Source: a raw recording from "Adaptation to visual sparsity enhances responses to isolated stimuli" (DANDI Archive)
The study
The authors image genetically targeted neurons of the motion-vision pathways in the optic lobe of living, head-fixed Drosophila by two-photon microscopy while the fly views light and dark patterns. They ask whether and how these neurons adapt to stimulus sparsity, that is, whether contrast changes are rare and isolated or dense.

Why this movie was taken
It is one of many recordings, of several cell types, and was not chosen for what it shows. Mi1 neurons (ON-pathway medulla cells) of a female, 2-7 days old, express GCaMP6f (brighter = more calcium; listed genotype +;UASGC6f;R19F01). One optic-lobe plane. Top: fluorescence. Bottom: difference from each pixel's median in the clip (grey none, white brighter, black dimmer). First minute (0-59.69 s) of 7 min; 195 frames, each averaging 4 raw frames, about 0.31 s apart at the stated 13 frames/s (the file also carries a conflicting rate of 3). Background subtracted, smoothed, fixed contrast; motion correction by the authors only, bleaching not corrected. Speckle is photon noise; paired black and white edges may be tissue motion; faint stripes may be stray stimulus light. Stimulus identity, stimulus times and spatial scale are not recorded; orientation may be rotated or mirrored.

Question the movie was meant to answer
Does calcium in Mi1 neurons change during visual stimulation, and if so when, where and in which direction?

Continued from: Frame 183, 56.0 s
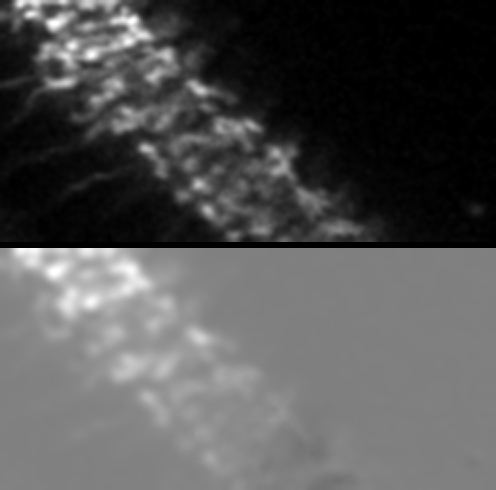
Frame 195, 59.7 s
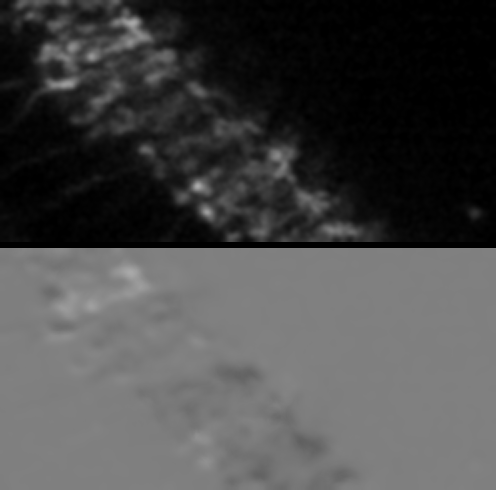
Mi1 calcium completes its passage from the far end, supplying the onward travel missing at 56.0 s. At 56.3 s the star-shaped tuft and the cluster beside it go from near or below median to their peak, and mid-band arbors peak on both flanks and between them, while columns inside the far-end group are already falling. By 56.6 s the tuft and cluster have lost more than half their gain, and mid-band holds on longest. This order fits a bright edge relieving L1 inhibition column by column.

The response is brief. By 57.2 s the tuft and that cluster are below median, and so are columns just past the far-end group, while mid-band still fades. Returning darkness, restoring inhibition, would explain this; focus drift could add to it.

The far-end group stays modestly raised to 59.7 s, against a sharp border with darkened columns through 59.1 s. This outlasts the clearance seen elsewhere, so local light probably sustains calcium entry there, although paired edges at 59.7 s show slight displacement. No new band-wide surge appears, as the roughly 6 s rhythm predicts. Across the minute, then, Mi1 calcium mainly rises in brief, travelling surges, with dips and local responses between.

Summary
Mi1 cells repeat once per visual column. From other work, light reduces L1's glutamate release, relieving inhibition of Mi1, with GABA also involved (PMC6845231); calcium enters and Mi1 probably excites T4 (PMC5435463). Here Mi1 calcium rose at 0.3 s and, at both ends within about 0.1 s, at 4.3 s. It then rose in nine travelling surges near 7.4, 13, 20, 25, 32, 37, 44, 50 and 56 s, roughly doubling or more. Arbors on both flanks and at depths between usually rose together, so the responses spanned the sampled depth of the columns. The surges near 13, 25, 37 and 50 s travelled from the star-shaped tuft's end to the far end; those near 7.4, 20, 32, 44 and 56 s ran the other way. Half-rise crossed the band in about 0.1 to 0.4 s. Most gain cleared within one or two seconds, with uneven tails. Between surges, small column groups brightened or dipped below median. Bright edges moving back and forth, with local light and darkness between, would fit but were not recorded.

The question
Yes, Mi1 calcium changes, mainly as brief increases across much of the band, about every 6 s from 7.4 s. Frames at 12.9–13.2, 19.4–20.0, 25.2–25.5, 37.2–37.5, 43.7–44.3, 49.5–49.8 and 56.0–56.3 s show when and where most clearly, because columns rise in sequence. Decreases occur too: after the 4.3 s surge the band falls about 40% below its earlier plateau, and many columns dip below median at 27.4, 51.7 and 57.2 s. These are less certain, since the median is not a true baseline. The slow mid-band low around 27–47 s is probably partly focus drift: one mid-band knot falls to about a quarter of its early quiet level while a far-end knot about doubles. Stimulus times are missing, so causation is inferred, but strongly: another fly's Mi1 cells in this study show surges about every 6 s that also alternate in direction, which a shared stimulus explains better than spontaneous activity. The movie does not test adaptation to sparsity.

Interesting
1. The leading end alternates at every surge from 7.4 to 56 s, so surges of like order recur about every 12 s. Gaps are about 5.8 s after a far-end start and 6.4 s after a tuft-end start, as expected if a reversing edge turns at points unequally far from these columns' view. I am confident of the rhythm and order, moderately of the cause. Stimulus logs or recordings in darkness would settle it.

2. The outermost fibre-free cluster joins clearly near 4.6, 7.7, 13, 25, 50 and 56 s but only weakly near 20, 32, 37 and 44 s, and brightens apart from its neighbours at 16.6, 28 and 54.8 s. Participation does not simply follow sweep direction. Its columns may see different local light, or surround inhibition may suppress them during some edges. This is moderately certain. Mapping its receptive field with small spots and edges of varied width would distinguish these.

3. Fibres brighten during the surges, often to 1.5 to 3 times their median above the tissue beside them, which makes haze from the band an unlikely sole cause and suggests calcium rises beyond the arbors. Slight focus shifts remain possible, so confidence is moderate. Sparse labelling, with imaging at higher magnification and voltage imaging, could show whether depolarisation opens calcium channels there.

